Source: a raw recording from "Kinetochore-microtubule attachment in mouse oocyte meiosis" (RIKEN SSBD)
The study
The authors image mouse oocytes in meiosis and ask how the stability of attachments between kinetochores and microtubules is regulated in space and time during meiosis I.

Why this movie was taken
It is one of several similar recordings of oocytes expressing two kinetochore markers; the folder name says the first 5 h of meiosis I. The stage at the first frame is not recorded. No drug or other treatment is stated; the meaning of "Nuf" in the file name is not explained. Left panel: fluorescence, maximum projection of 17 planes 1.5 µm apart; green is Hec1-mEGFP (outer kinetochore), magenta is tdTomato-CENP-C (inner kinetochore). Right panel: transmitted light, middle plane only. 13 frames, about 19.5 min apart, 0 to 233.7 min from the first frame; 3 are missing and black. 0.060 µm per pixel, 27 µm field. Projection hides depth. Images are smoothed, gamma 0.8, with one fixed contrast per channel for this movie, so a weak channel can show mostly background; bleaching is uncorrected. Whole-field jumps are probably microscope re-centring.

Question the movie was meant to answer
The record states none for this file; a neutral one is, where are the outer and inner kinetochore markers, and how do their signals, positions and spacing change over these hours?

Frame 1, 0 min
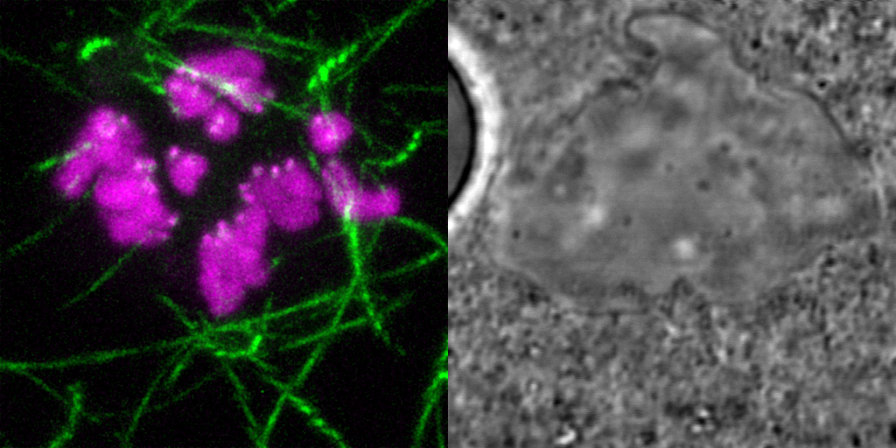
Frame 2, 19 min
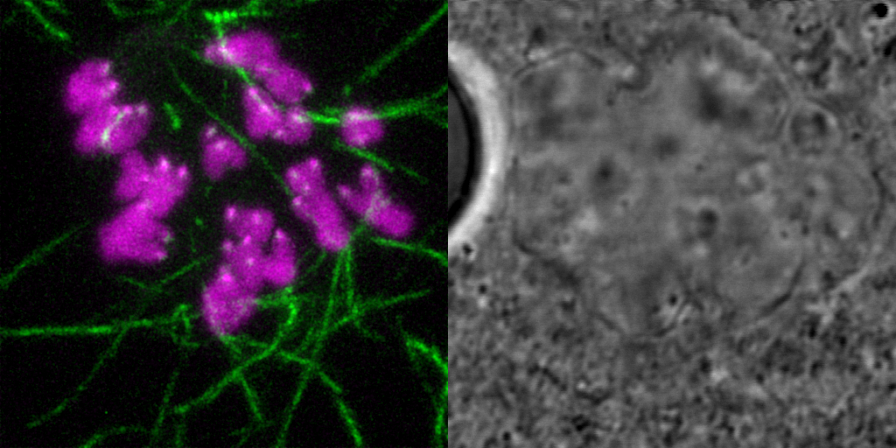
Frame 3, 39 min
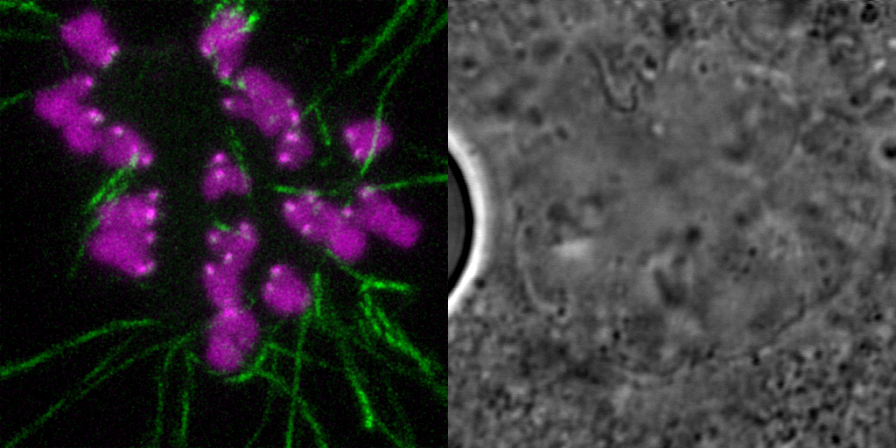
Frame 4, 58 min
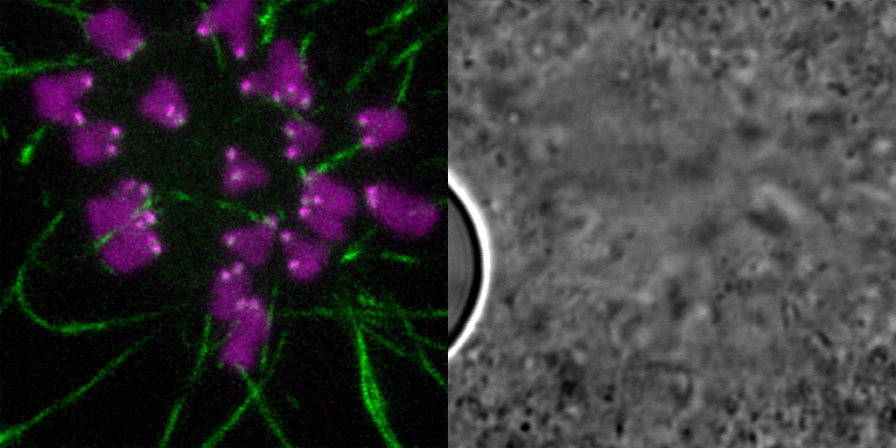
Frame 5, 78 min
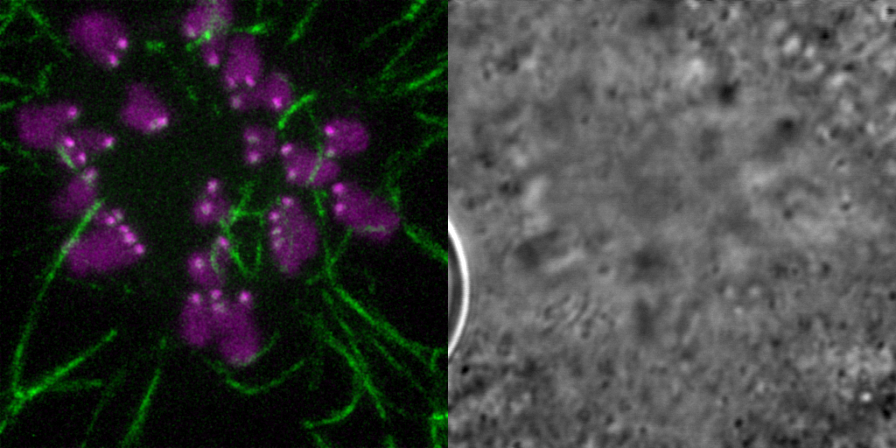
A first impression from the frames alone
Long Hec1 filaments are lost while kinetochore Hec1 persists, and spindle fibres never gain the same coat. Seen: Hec1-mEGFP is initially brightest on long filaments around the nuclear area. They decline slowly through frame 7, are mostly fragments by frame 10, and only a short rod outside the spindle remains at frame 13. Hec1 at CENP-C dots stays visible throughout, so uniform bleaching cannot easily explain the loss. A fibrous spindle is visible in transmitted light by frame 10 but carries only a diffuse haze. Inference: either excess Hec1 binds a special, temporary set of cytoplasmic microtubules, or it forms polymers of its own, perhaps with its partner Nuf2 if 'Nuf' in the file name means that. Loss in the window when the spindle becomes visible could reflect cell-cycle kinase activity weakening Hec1-microtubule binding, or tubulin drawn into the spindle. A sister oocyte has filaments around an intact nucleus and keeps some beside a belt-stage spindle, so loss is not a precondition for a spindle. The background does not describe the filaments, and they may be an expression artefact.

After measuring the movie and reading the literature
Hec1-coated filaments fade from around oocyte spindle
In four of four mouse egg cells made to carry a glowing version of a chromosome-attachment protein, long threads carrying that protein became scarce in the imaged region around the forming spindle, while the protein remained at the chromosomes.

What makes the filaments, and what removes them, is untested: these movies have no tubulin label, microtubule drug, expression control or whole-cell view.

What is seen is robust but local. In four of four oocytes expressing Hec1-mEGFP, filaments carrying Hec1 are plentiful early and scarce at the end, in the region around the forming spindle. Summed filament contrast falls about 36-fold in the main movie, 16-fold in L7 and 27-fold in L20. L18 rises 2.6-fold first, then falls to near zero. The reader's slow decline therefore describes two of four. In the one movie starting with an intact nucleus, L7, filaments already surround it, so they precede the spindle.

Hec1 persists at kinetochores, but not always at constant level. It falls 25-40% late in the main movie and about 43% in L20, while filaments fall about 95% over the same windows. In L26, imaged each minute, kinetochore signal also fades, 110 to 83 by frame 7. Bleaching thus contributes, and with a fixed threshold it exaggerates lost length, but is unlikely to be the sole cause. An apparent early rise at kinetochores is confounded by bright chromatin and is not used.

Projection and sampling matter. The view covers about 27 x 27 x 24 µm of a larger cell, is re-centred, and loses depth. At about 5 h L26 still has drifting rods and, in one frame, a long filament. Displacement can therefore account for part, possibly much, of the decline. Whole-cell loss is not shown.

The second claim, that spindle fibres never gain the coat, is not established. Late frames inspected show haze over the spindle without matching fibres, but L20 frames 10 and 14 have short lines in or over the spindle, the MII spindle signal is striped, and the display floor hides weak binding. A density measurement gave conflicting results and was rejected.

The simplest reading, about 60%, is an expression-dependent coat on cytoplasmic microtubules left from prophase. Hec1-Nuf2 heads bind microtubules, and human cells dismantle interphase microtubules on entering mitosis. Hec1 polymers, about 25%, remain a serious rival because of the free rods. Kinase control is supported only by analogy.

The nearest paper opened, PMC3659288, reports endogenous Hec1 mostly outside the nucleus at GV and at kinetochores after breakdown. The filament form and its local decline are what may be new. The source paper was unavailable; its abstract does not mention filaments.

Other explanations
1. Polymers or bundles of Hec1 (with Nuf2 if present) without microtubules, 25%. For: thick rods with no visible spindle link; the L26 rod measures 3.0, 3.7, 3.4, 2.4 and 3.0 µm in frames 1-5 while reorienting (same rod inferred). Against: long radial arrays resemble microtubules.
2. Other or mixed identity, 15%.
Separately, for the disappearance: displacement by spindle growth, re-centring and limited sampling probably contributes and could be a large part. For: 27 x 27 x about 24 µm region; rods remain at about 5 h and a long filament passes in L26 frame 7. Against as sole cause: decline in 4 of 4, including image corners, but peripheral density was not validly measured. Bleaching or dimming: a contributor (kinetochores fall up to 43% late in 2 of 4), about 5% as sole cause, because filaments fall about 95% in the same windows; kinetochore exchange from an unbleached pool could weaken that comparison. Transfer of Hec1 from filaments to kinetochores: untested; the early kinetochore rise is confounded by chromatin signal. Bleed-through: excluded.

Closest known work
Nearest: PMC3659288 (passages opened). Endogenous Hec1 in mouse oocytes lies mostly outside the nucleus at GV and forms kinetochore foci after breakdown. Same: the cytoplasm-to-kinetochore order. Left as new: filament form of expressed Hec1 and its slow local decline; its figures were not seen, so even this is provisional.
PMC5778756 (passages opened): HeLa interphase microtubules are dismantled at mitotic entry; a non-phosphorylatable MAP7 leaves clumps into metaphase. Same kind of process; different cell, protein and timing.
PMC7253481 (passages opened) and PMC12214816 (passages opened): express tagged Ndc80, in one case with Nuf2, in mouse oocytes; no cytoplasmic filaments in passages read. PMC7054225 (passages opened): Hec1 tail phosphorylation lowers microtubule affinity. PMC3030568 (passages opened): EGFP-Hec1 in human mitosis; no filaments in passages read. PMC11503394 and PMC4501430 (passages opened): perinuclear tubulin and microtubule organising centres in oocytes.

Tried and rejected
Territory density: territory badly segmented and kinetochores counted as filament. Its numbers do not show consistent exclusion: in main frames 10-13 density is as high or higher inside (0.018-0.025 against 0.007-0.018), whereas L20 frames 10-12 give 0 inside and 0.020-0.055 outside. Neither is used as proof. The inverted-image control in a check measures dark halos beside real filaments and is not a fair null. MII rod detection gave scattered 1-2 µm objects, no claim. Early kinetochore rise rejected as evidence because chromatin confounds spot finding. One literature search was refused, allowance used.

